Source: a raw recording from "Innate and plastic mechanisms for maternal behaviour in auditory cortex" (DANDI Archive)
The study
Mouse pups away from the nest emit ultrasonic distress calls, and virgin females can learn to retrieve them while co-housed with a mother and litter. The authors imaged calcium in excitatory or inhibitory neurons of female auditory cortex during tones, pup calls and altered calls, to ask how much call sensitivity is innate and how experience and oxytocin shape it.

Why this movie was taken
It is one of many recordings in the collection, not chosen for its content, and may be uneventful. It shows left auditory cortex in vivo in a pup-experienced (co-housed) virgin C57BL/6 female. Two-photon imaging of a calcium indicator (type not recorded) in excitatory neurons; a cell brightens as calcium rises with firing. Pitch-shifted versions of a pup call were played; the label suggests call 71b, listed as prototypical, shifted by 3, 6 and 9 semitones (our reading). Sound times are not stored. One grey panel, 232 frames about 0.26 s apart, 0 to 59.14 s, an excerpt (raw frames 235-468 of 980). Running mean of 3 frames (0.8 s), so brief events are blurred; light smoothing, fixed contrast, gamma 0.7; no motion or bleaching correction. Scale not recorded; the picture may be rotated or mirrored.

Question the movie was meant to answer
Do excitatory neurons in this field change in brightness while pitch-shifted pup calls are played, and if so which ones, when and for how long?

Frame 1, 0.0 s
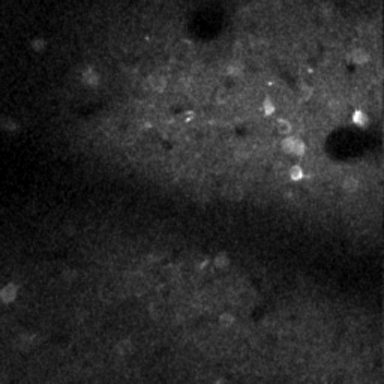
Excitatory neurons of left auditory cortex, set in a dim felt of dendrites and axons, are being sampled in one optical section, probably in the upper layers, though depth is not recorded. Sound-driven input from thalamus and neighbouring cortical cells depolarises these neurons; when they spike, calcium channels open and the indicator brightens, then fades over a second or so as pumps clear the calcium. The experiment asks whether neurons that respond to a pup call tolerate a shift in its pitch, a tolerance that co-housing might broaden.

At this moment only a sparse set of somata stands out from the neuropil. Two cells near a large vessel show the indicator confined to cytoplasm around a dark nucleus, and the brighter one gives off a short process, probably a dendrite. Others look filled, including a close pair between them and the bright cell at the vessel's edge; strong expression, indicator in the nucleus or a section missing the nucleus could explain this as well as high calcium. Blood excludes indicator, so vessels appear as dark ovals, and the broad dim band is probably the shadow of a surface vessel. One frame cannot separate firing from expression, so this serves as the reference.

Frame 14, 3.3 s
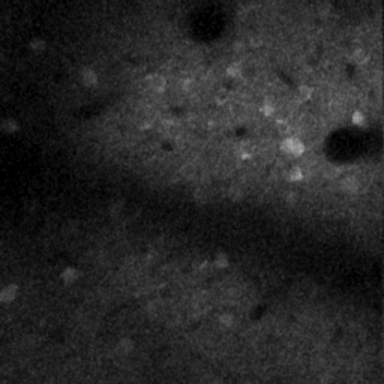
One excitatory neuron on the far side of the vessel shadow, near the soma at the field's edge, probably fired a short burst: almost invisible at first, it brightens nearly threefold between about 0.5 and 1 s, falls by half within another 2 s and is still slightly raised at 3.3 s. Spikes would load its cytoplasm with calcium faster than pumps clear it, giving this quick rise and slow fall. No sound times are stored, so the burst cannot be assigned to a call.

Meanwhile three cells are probably clearing calcium from activity that began before or just after the excerpt opened. The vessel-edge cell loses about half its brightness, the pointed cell above the close pair dims, and the ring-shaped cell with a process rises slightly to 1.3 s and then falls. Bright specks in the neuropil fade too, probably stretches of active neurite. Loss of focus is a poor explanation, because small vessels keep their outlines and the close pair and other quiet somata stay nearly constant; the pair's steadiness favours stable expression over ongoing firing. A small spot near the pair appears at 3.3 s, probably another active neurite crossing the plane.

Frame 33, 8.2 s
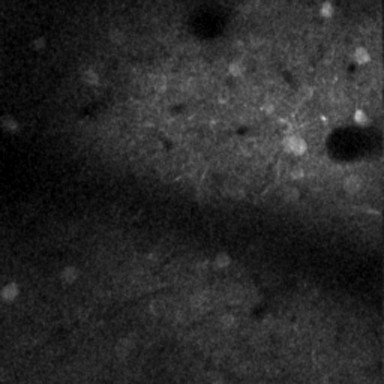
Several excitatory neurons fire in close succession, starting at about 4.4-4.6 s, when many fine neurites also light up. A soma at the field margin, beyond the vessel-edge cell, rises fourfold by 6 s with a beaded process, probably its dendrite, then fades. Its neighbour beside a small vessel brightens from a faint ring and is still raised at 8.2 s. The field-edge soma across the vessel shadow triples by 5.9 s and falls by half soon after, and a ring-shaped soma on the same side of the shadow as the pair, but far from it, flashes at 5.4 s and is gone within about 2 s. The vessel-edge cell follows later, doubling between 6.1 and 6.9 s, with a smaller rise in the soma below the close pair.

Each shows a rise of about a second and a slower fall, as expected for calcium entering with spikes and then being cleared. Quiet somata, the close pair and small vessels hardly change, so refocusing is a poor explanation. The near-simultaneous onset would suit a shared sound or a spontaneous volley in the local network, but no call can be assigned. By 8.2 s thin processes cross the ring above the pair, which itself persists.

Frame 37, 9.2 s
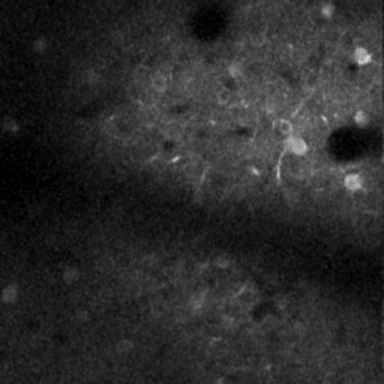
A second burst of activity spreads through the field over this second. The large ring-shaped neuron on the far side of the vessel climbs from a faint disc at 8.4 s to a bright, spiky soma by 9.2 s, more than doubling, so it is probably spiking. At the same time neurites across the field brighten and the neuropil rises by about a tenth, as expected if many axons and dendrites load with calcium together. The member of the close pair nearer the vessel begins a slight rise at the end of the interval.

A process below the close pair and another running from above toward the ring-shaped soma light up together. They may be two stretches of one dendrite passing close to the pair, belonging either to the partner cell or to a neuron outside the plane. The vessel-edge cell and the field-edge soma across the shadow keep dimming, consistent with clearance after their earlier rises.

Small vessels keep their outlines and the ring above the pair keeps its nucleus throughout, so a shift in depth can explain little of this. Shared input, from a sound or from within the network, is likelier, although no call can be assigned.

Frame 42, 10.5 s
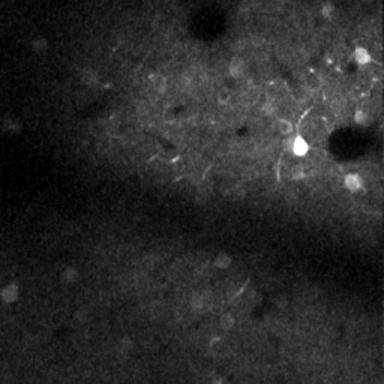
One excitatory neuron, the member of the close pair nearer the large vessel, probably fires a strong burst. It rises modestly from about 9.2 s, brightens around a darker nucleus at 10.0-10.2 s, and by 10.5 s fills the display's range, hiding its true peak. Its partner stays level, so refocusing is a poor explanation. Calcium entering through channels opened by spikes probably loads the cytoplasm first, which weakens my earlier reading of this cell as filled with indicator. A beaded process and a fainter one toward the vessel appear with the soma, probably its dendrites, as expected if spikes spread back into them. The older process beside the pair does not brighten further, so it probably belongs to another cell.

The burst is not solitary. The small-vessel soma brightens again from about 9.0 s, by roughly two-thirds, with bright specks beside it from 9.7 s that are probably active neurites, and the ring-shaped neuron beyond the large vessel stays raised. Small vessels hold their outlines through this. Several cells are therefore responding within about 2 s of each other, though each with its own onset. No call can be assigned.

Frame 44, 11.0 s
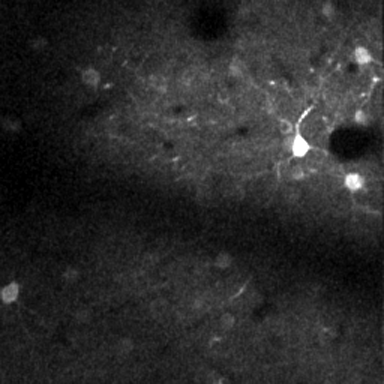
Excitatory neurons on both sides of the vessel shadow now rise together. The first burst cell is at the display limit, so the better evidence for it is its thick upper dendrite, which brightens at each step to 11.0 s, along with the thinner process toward the large vessel. Spikes spreading back from the soma would open calcium channels in these branches, although the running mean stretches the rise. The tapered soma and branching suggest a pyramidal cell. The neuron beyond the large vessel nearly doubles from its 10 s level and reaches the display limit with a process, so it is probably bursting too.

The vessel-edge cell gains about a third, the field-edge soma across the shadow climbs steeply, and a distant spiky soma emerges. Many specks and neurites brighten in the same half second. Quiet somata and small vessels do not change, so this is probably a shared volley of firing, driven either by sound or by the network itself. The small-vessel soma, already bright, adds little.

A faint process now leaves the burst cell's base and approaches the older process beside the pair, so my assignment of that process to another cell is less secure; yet that process fades as the soma's other branches brighten.

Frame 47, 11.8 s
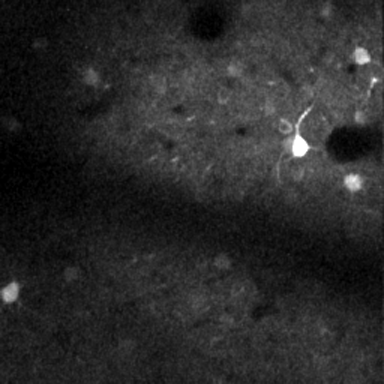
The shared volley is ending, and the cells that fired begin to clear calcium at different rates. The neuron beyond the large vessel, at the display limit a second ago, has already lost about a quarter of its brightness and its short process. The vessel-edge cell also dims by nearly a third. The field-edge soma across the shadow peaks later, at about 11.5 s, and the distant spiky soma peaks just before it and then fades.

The bursting pyramidal-like neuron remains loaded. Its soma is still at the display limit, so any early decline there is hidden, but the upper dendrite holds to about 11.3 s and then weakens, and the branch toward the large vessel shortens. Thin branches can clear calcium faster than a soma, which would fit spiking having slowed or stopped. Neuropil specks and a bright neurite across the shadow fade over the same time, as expected if they too were active.

The ring-shaped soma above the pair keeps its dark nucleus and small vessels keep their outlines, so the plane is probably steady. The older process seems to run up toward the dim partner, beside a separate faint branch from the burst cell, again favouring a different owner, possibly the partner.

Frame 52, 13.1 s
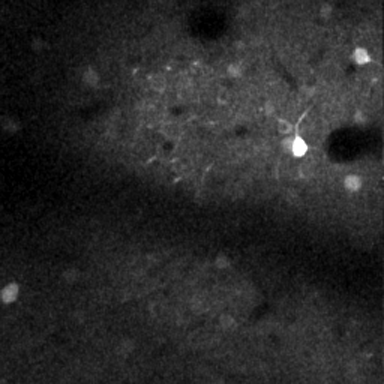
Most of the cells that fired near 11 s are clearing calcium, while the first burst cell holds its load. The neuron beyond the large vessel falls to half its peak within about 1.5 s, and the field-edge soma across the shadow and the vessel-edge cell fade smoothly. The small-vessel soma behaves differently: it stays bright and peaks only at about 12.3 s, so it probably kept firing after the others stopped.

The bursting pyramidal-like neuron remains at the display limit about 2.6 s after first reaching it. A strong burst with a hidden peak, continued spiking or slow indicator decay could all explain the persistence, but its neighbours' faster decay makes a slow indicator alone less likely. Its upper dendrite keeps dimming and thinning to 13.1 s, and the branch toward the large vessel is nearly gone by about 12.5 s, supporting faster clearance in thin processes.

New specks emerge in the neuropil from 12.5 s, probably other active neurites. The older process fades along with the burst cell's branches, so its owner remains unsettled. The partner soma stays dim, giving no sign of a shared burst.

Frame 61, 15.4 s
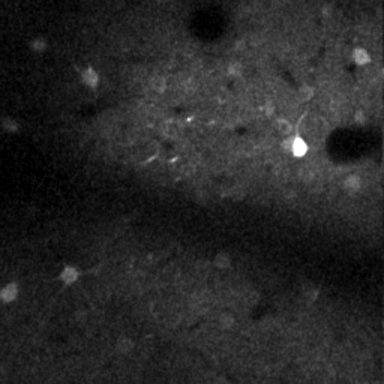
A second excitatory neuron, across the vessel shadow beside the field-edge soma, fires a burst. It stays a faint disc until about 14.3 s, begins to brighten by 14.6-14.8 s, and by 15.4 s has tripled into a bright soma with thin radiating processes, as expected if spikes spread into its dendrites. Its neighbour dims slightly, which argues against a gain in focus. It is the neuron that brightened in the first second, so it has fired at least twice.

On the opposite side of the shadow, far from the first burst cell, the spiky soma brightens again from about 13.3 s, nearly doubling by 15.4 s, and a fainter one beyond it starts at 14.6 s, close to the second burst cell's onset. Both are probably firing, because quiet somata and vessels do not change. The vessel-edge cell and the soma beyond the large vessel keep clearing.

The first burst cell's core stays at the display limit for nearly 5 s while its upper dendrite dims further, but the clipped area begins to shrink by about 15 s. That suggests a very high hidden peak now falling, perhaps prolonged by further spikes.

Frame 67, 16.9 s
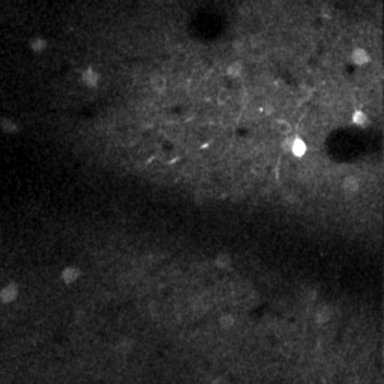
The vessel-edge neuron fires a strong burst. Its soma is faint until about 15.9 s, begins to rise at 16.1 s and climbs fastest from 16.4 to 16.9 s, nearly tripling, with a short process, probably a dendrite. In the same second the process below the close pair returns, a bright neurite segment and a speck emerge in the neuropil, and several thin twigs appear beside the burst cell's upper dendrite. These are probably neurites active with it, because quiet somata, the pair's partner and small vessels barely change. On the far side of this neuropil the faint outlying soma climbs to its peak at 16.6 s, and across the shadow another dim soma brightens from about 15.9 s.

A shared volley, rather than one cell, again seems likely, though most neurons in view take no part.

The second burst cell loses its processes by about 16.1 s and dims by about a quarter, consistent with calcium clearance after a short burst. The first burst cell's core remains at the display limit for over 6 s, so sustained or repeated spiking, unusually slow clearance or a very high hidden peak remain possible.

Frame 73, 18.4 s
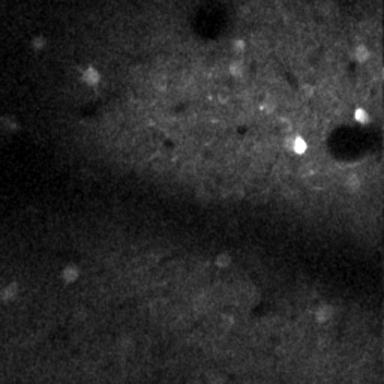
Firing passes from cell to cell while the vessel-edge neuron stays loaded with calcium. That neuron reaches the display limit at about 17.4 s and holds near it to 18.4 s as its short processes disappear, as expected if thin branches clear first. A soma near the round vessel at the field's edge more than doubles from 17.4 to 17.9 s and falls by half within a second; its immediate neighbour barely changes, so this is probably a brief burst of one or a few spikes. On the far side of this neuropil, the spiky soma, still raised from its last response, begins a new rise at 18.2 s.

The burst neuron's upper twigs join into one forked process at 17.2-17.4 s and then vanish, together with the process below the close pair and the bright neurite segments, probably as calcium clears. From about 18 s the tissue also starts to slide slightly sideways, so a little loss of focus may hasten the disappearance. The burst soma's core remains at the display limit, now for nearly 8 s, but the clipped area is still shrinking.

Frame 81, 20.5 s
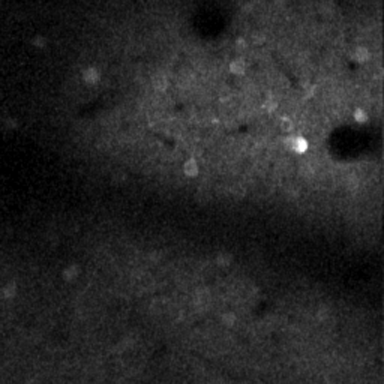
The two brightest excitatory neurons are clearing calcium while others start to fire. The vessel-edge neuron dims at nearly every step, losing half its brightness by about 20 s, a plausible decay after its burst. The first burst cell's core remains very bright, but its saturated area keeps shrinking and the whole soma now dims, with one side grading into its partner.

Meanwhile a soma near the shadow, with an upward process that is probably a dendrite, appears at about 19 s and doubles against its surroundings by 20 s. Its dark nucleus fits calcium loading the cytoplasm, and a small vessel close by keeps its outline, so firing is likelier than refocusing. The spiky soma peaks at 18.9 s and then falls by half. Near the round vessel, the small soma continues to fade after its brief burst, and a fibre along the large vessel's edge brightens by 18.7 s and is gone by 20.2 s.

The tissue slides sideways by a small fraction of a soma's width, furthest at 19.5 s, and may tilt a little in depth. The ring-shaped soma above the pair and the small vessels persist through it.

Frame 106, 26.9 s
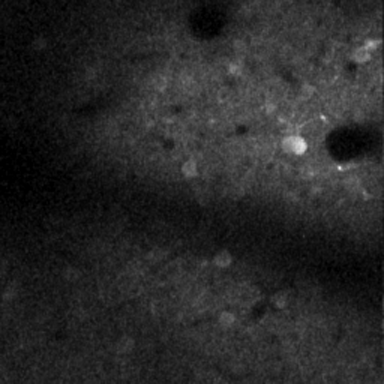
The first burst neuron is clearing its calcium load. Its core leaves the display limit by about 23 s and dims gradually to about 25 s, ending closer to its partner's brightness, while the partner does not dim with it, so defocus alone is a poor explanation. A decline over several seconds is slower than its neighbours' and may be prolonged by tapering spikes. The vessel-edge neuron fades faster and is almost lost by 23.6 s, consistent with clearance. The soma near the shadow fires again, rising by nearly half from 22.3 to 23.0 s and then fading slowly.

After a quiet stretch, activity returns across the field at 26.4-26.9 s. Forked neurites light up above the burst cell, bright specks flank the large vessel, the small-vessel soma rises by about half with its neurites, and two somata emerge across the shadow. Almost nothing dims at that moment, while quiet somata and small vessels hold, so this is probably a synchronous volley of firing, not a change of plane. Because the forked neurites appear while the burst soma gains little, they probably belong partly to other cells.

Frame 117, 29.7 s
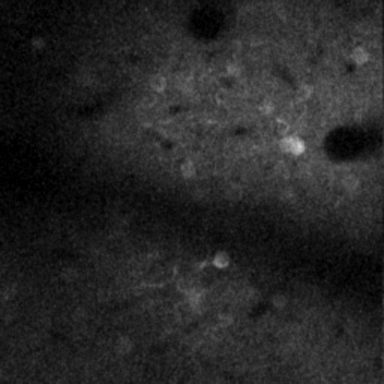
An excitatory neuron just across the vessel shadow fires a brief burst. It is one of the somata that began emerging at 26.9 s. By 27.4 s its cytoplasm has brightened around a darker nucleus, and it peaks at about 27.9 s, more than tripled, before losing half its rise in the next 2 s. Its thick side process, probably a dendrite, rises and falls with the soma, as expected if spikes let calcium into both. The quick rise and decay contrast with the first burst cell's long plateau and would suit a short spike train, although no call can be assigned.

It does not fire alone. A dimmer soma beyond it on the same side triples at about the same time, and the outlying soma on the far side of the upper neuropil triples by 27.4 s. All begin within about half a second, as expected for shared input. The specks flanking the large vessel and the neurites beside the small-vessel soma vanish by about 27.9 s, probably as calcium clears. A diffuse patch and fine neurites beyond the new cell rise later, from about 28.7 s, perhaps dendrites joining in. The first burst cell fades slightly further, with no renewed burst.

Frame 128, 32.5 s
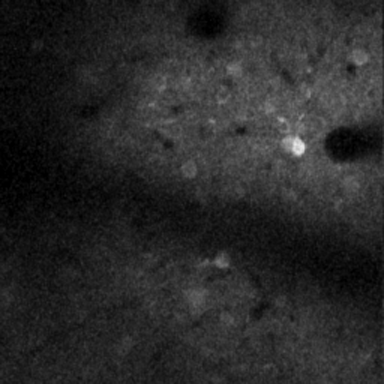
The first burst neuron fires again, about 21 s after its first burst began. Its soma falls closest to its partner's level by about 30.2-31.2 s, begins to rise at 31.5 s and climbs by about half by 32.5 s, when a bright rim surrounds a slightly darker nucleus. As before, calcium entering during spikes probably loads the cytoplasm first. A thin upper process, probably its dendrite, shows faintly at 31.5 s and clearly by 32.0 s. The partner stays nearly constant, so the pair is not responding together.

A speck flashes into the neuropil at 32.0 s and other fine neurites brighten, probably axons or dendrites active in the same moment, since almost nothing dims as they appear. The small-vessel soma gains only slightly. Across the shadow, the briefly active neuron stays at a low, nearly level brightness after its earlier fall, with its ring patchy, consistent with most of its calcium having cleared. The soma near the shadow also continues to fade slowly. Whether the same call drove both bursts cannot be told.

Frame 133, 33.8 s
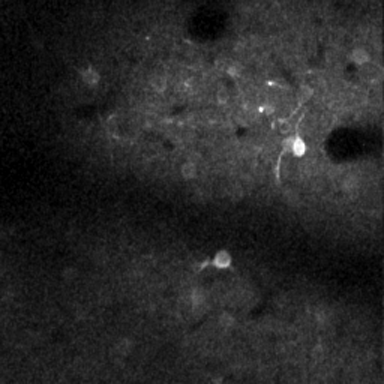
Two excitatory neurons on opposite sides of the vessel shadow fire together from about 33.3-33.5 s, as part of a wider volley. The first burst cell's earlier rise stalls and its soma dips slightly by 33.0-33.3 s before jumping toward the display limit at 33.8 s, when its upper dendrite also brightens, so spiking probably came in two bouts. Across the shadow, the briefly active neuron more than doubles between 33.0 and 33.8 s, brightening around its nucleus together with its side dendrite: a second calcium rise. The distant spiky soma begins to rise at the same moment.

A compact spot touching the pointed cell above the pair flares nearly threefold, probably an active bouton or dendrite segment rather than that soma, which gains little.

The process below the pair and the one running from above toward the ring appear from 33.0 s, before the somata climb, just as they did before the 10 s burst. Their joint appearance suggests one dendrite passing close to the pair; it joins the partner's side, but the partner does not brighten, so its owner may lie outside the plane. The ring and small vessels stay in view, although the background texture begins to change slightly, so a small movement cannot be excluded.

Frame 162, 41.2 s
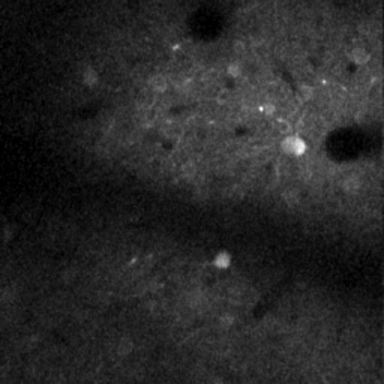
Two excitatory neurons on opposite sides of the vessel shadow reach a calcium peak close together, then clear it over several seconds. The first burst cell is at the display limit by 34.1 s, and the briefly active neuron is brightest at 35.1 s, at more than four times its level before this burst, with its side dendrite and base lit. That neuron and its dendrite then fade to 41.2 s, taking nearly 4 s to lose half the rise, about twice as long as after its 28 s peak, perhaps reflecting a longer spike train. The first burst cell dips at 36.1 s and regains the limit by 36.6-37.1 s, probably with further spikes, then dims clearly from 38.7 s. The spiky soma peaks at 34.8 s and falls by half. Shared input could align them, but no call can be assigned.

The compact spot beside the pointed cell peaks with them and decays over about 8 s, and beaded neurites at the field's edge and in the neuropil brighten again at 37-39 s.

The process below the pair is lost by about 35 s, and faint somata at the shadow's margin come and go at 34-36 s. Background texture changes most then, so a small shift in depth probably occurs, but it is too brief to produce the long declines.

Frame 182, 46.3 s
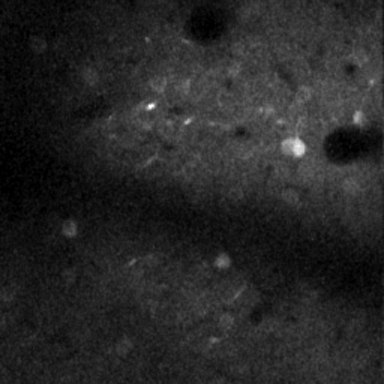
The vessel-edge neuron and then a soma across the shadow fire while the briefly active neuron clears calcium. The vessel-edge cell is nearly invisible until 43.8 s, more than doubles by 44.5 s and rises a little further at 46.1 s before slipping back. The distant soma across the shadow appears from 45.1 s and rises almost fivefold by 46.1 s. It lies nearer the shadow than the second burst cell, so it is a different neuron, active here for the first time. The faint outlying soma beyond the upper neuropil also begins to rise at 45.3 s.

The ring above the close pair blurs at 44.5 s because the tissue jumps briefly sideways, then returns; it marks the same plane in which both cells had been dark, favouring calcium. Bright neurites also appear in the neuropil at 45.6 s, probably active dendrites or axons in the same volley. A faint soma near the shadow brightens abruptly at 43.0 s, holds to 44.5 s and is faint by 46.3 s, probably a weak response.

The first burst cell stops dimming and shows small rises, suggesting further spiking, while its partner stays dimmer and level. No call can be assigned.

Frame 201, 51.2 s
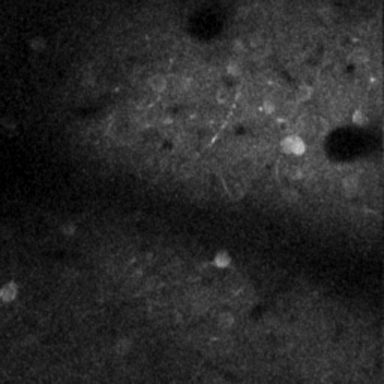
A neuron just below the close pair fires a brief burst. It is barely visible until about 48.1 s, a bright ring around a dark nucleus by 48.6 s and a filled soma at 49.7 s, then fades by 51.2 s. It doubles within about a second, and calcium probably loads the cytoplasm before the nucleus. The pair beside it stays bright throughout: the first burst cell dims toward its steadier partner until about 50.4 s, suggesting clearance.

Across the shadow, the field-edge soma triples from 46.9 to 47.6 s and then fades, while the distant soma lit at 45.6 s loses about half its rise by 47.9 s and shows a smaller second rise at 49.4 s. The briefly active neuron brightens modestly by 50.4-51.2 s and shows a side process, probably renewed spiking.

At 51.2 s activity spreads again. A beaded neurite lights up across the neuropil, possibly an axon with boutons, other fibres brighten, the vessel-edge cell returns and the field-edge soma starts a new rise. Quiet somata and small vessels hold and little dims, so a shared volley is likelier than refocusing. No call can be assigned.

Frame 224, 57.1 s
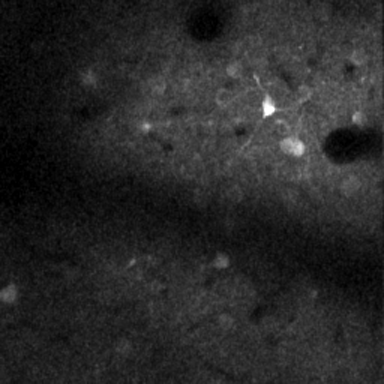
An excitatory neuron above the close pair fires a strong burst within the last second. Its soma stays a dim disc through 56.6 s, then triples almost to the display limit by 57.1 s, with a tapered upper process, a side branch and finer ones from its base, as expected if spikes spread from a pyramidal-like cell into its dendrites. The close pair and nearby vessels barely change, so refocusing is a poor explanation.

Earlier, several neurons complete the volley that began at about 51.2 s. The first burst cell and the field-edge soma across the shadow peak together at 52.2 s, each with processes, just after a brief rise in the vessel-edge cell, and the distant spiky soma follows by 52.7 s. The field-edge soma gains most, more than fourfold, and loses half within 2 s; the spiky soma fades more slowly. The beaded neurite is lost by 53.3 s, consistent with quick clearance in a thin axon. Shared input could align these cells, but no call can be assigned.

A compact spot flares more than threefold from 53.0 to 53.5 s and decays smoothly to 57.1 s; it may be an active process crossing the plane or the cap of a small soma. The briefly active neuron dims, consistent with clearance.

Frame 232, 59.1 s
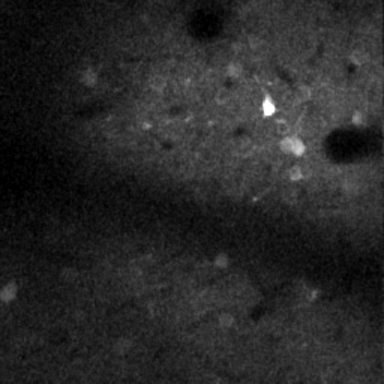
The newly active neuron above the close pair probably stops or slows its firing while its soma stays loaded with calcium. Its upper, side and basal processes are brightest at 57.3-57.9 s, as expected if spikes had spread into its dendrites. The basal and side branches then fade and are nearly lost by 58.9 s, while the upper one thins. Thin branches probably clear calcium faster. The soma's core stays at the display limit until the excerpt ends, but its clipped area shrinks by about a third after 57.9 s, so it is probably starting to clear; its full duration is unknown.

The neuron just below the pair, active at about 49 s, fires again: faint at 58.1 s, it brightens around its nucleus and about doubles by 58.9 s. The vessel-edge cell also rises modestly to 58.4 s, and a small compact element across the shadow flares. Specks along a line in the neuropil strengthen by 57.9 s, possibly boutons on an active axon. The ring above the pair and the pair itself stay in place, so these are probably calcium signals from cells sharing input with the large burst or recruited by it. No call can be assigned.

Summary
Excitatory neurons in auditory cortex spike when synaptic input depolarises them. Calcium entering during spikes brightens the indicator until pumps clear it. Here about fifteen somata rose, mostly two- to fivefold within about a second, and fell over about 1-4 s, against a dim neuropil. One member of the close pair burst from about 10 s, kept its core at the display limit until about 20 s, cleared by 25-30 s and rose again at 31-37 s and at 52 s. The neuron beyond the large vessel burst at 8.4-11 s. The vessel-edge cell on its near side rose at about 7, 17, 44-46, 52 and 58 s. The field-edge soma across the shadow rose at 6, 11.5, 47.6 and 52 s, and another neuron there at 28 and 35 s. A cell below the pair rose near 49 and 58 s, and the pointed cell above it burst at 57 s.

Many onsets, with neurites lighting up around them, clustered into volleys at about 4.5, 9-10.5, 16.5, 26.6, 33.5, 45, 51 and 57 s, each recruiting a different set of cells. Focus changes explain little of this: small vessels and quiet somata persisted throughout. The tissue slid slightly near 18-21 s and probably shifted a little in depth at 34-36 s.

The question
The movie answers this partly. Several excitatory neurons did change brightness, for about 1 s up to 10 s. The clearest are the first burst cell, which reached the display limit at 11.0 s while its partner stayed level, the pointed cell at 57.1-59.1 s, the field-edge soma and the neuron across the shadow. Across the volleys, quiet somata changed by no more than about a fifth while active ones doubled to quadrupled, which favours calcium over refocusing. The faintest cells and single neurites remain less certain. Without sound times, the movie cannot say whether any cell responded to a call or preferred a pitch.

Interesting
The burst cell's plateau of about 10 s far outlasts its neighbours' half-decays of 1-4 s. Sustained firing, repeated responses to successive calls or overloaded calcium buffering could explain it. I am fairly sure of the duration but unsure of the cause, because saturation hides the peak. Unclipped traces aligned to sound, or targeted electrical recording, would test this.

The touching pair behaved differently, and cells flanking the large vessel had their main bursts at different times (11 and 17 s). Neighbours may receive different inputs or prefer different sounds; local variability in frequency preference is established in mouse and ferret auditory cortex [PMC7269667]. I am fairly sure of the difference, less of its cause. Repeated calls and tones would test it.

The volleys are the likeliest trace of shared input. Many lie near multiples of 5.9 s apart, but those at 9 and 26.6 s do not, and a similar recording from the same mouse shows no such rhythm, so confidence that calls drive them is low. Spontaneous network events or arousal could do the same; coordinated ensembles have been described in auditory cortex of other animals [PMC6017807]. Sound times with body tracking would separate these.

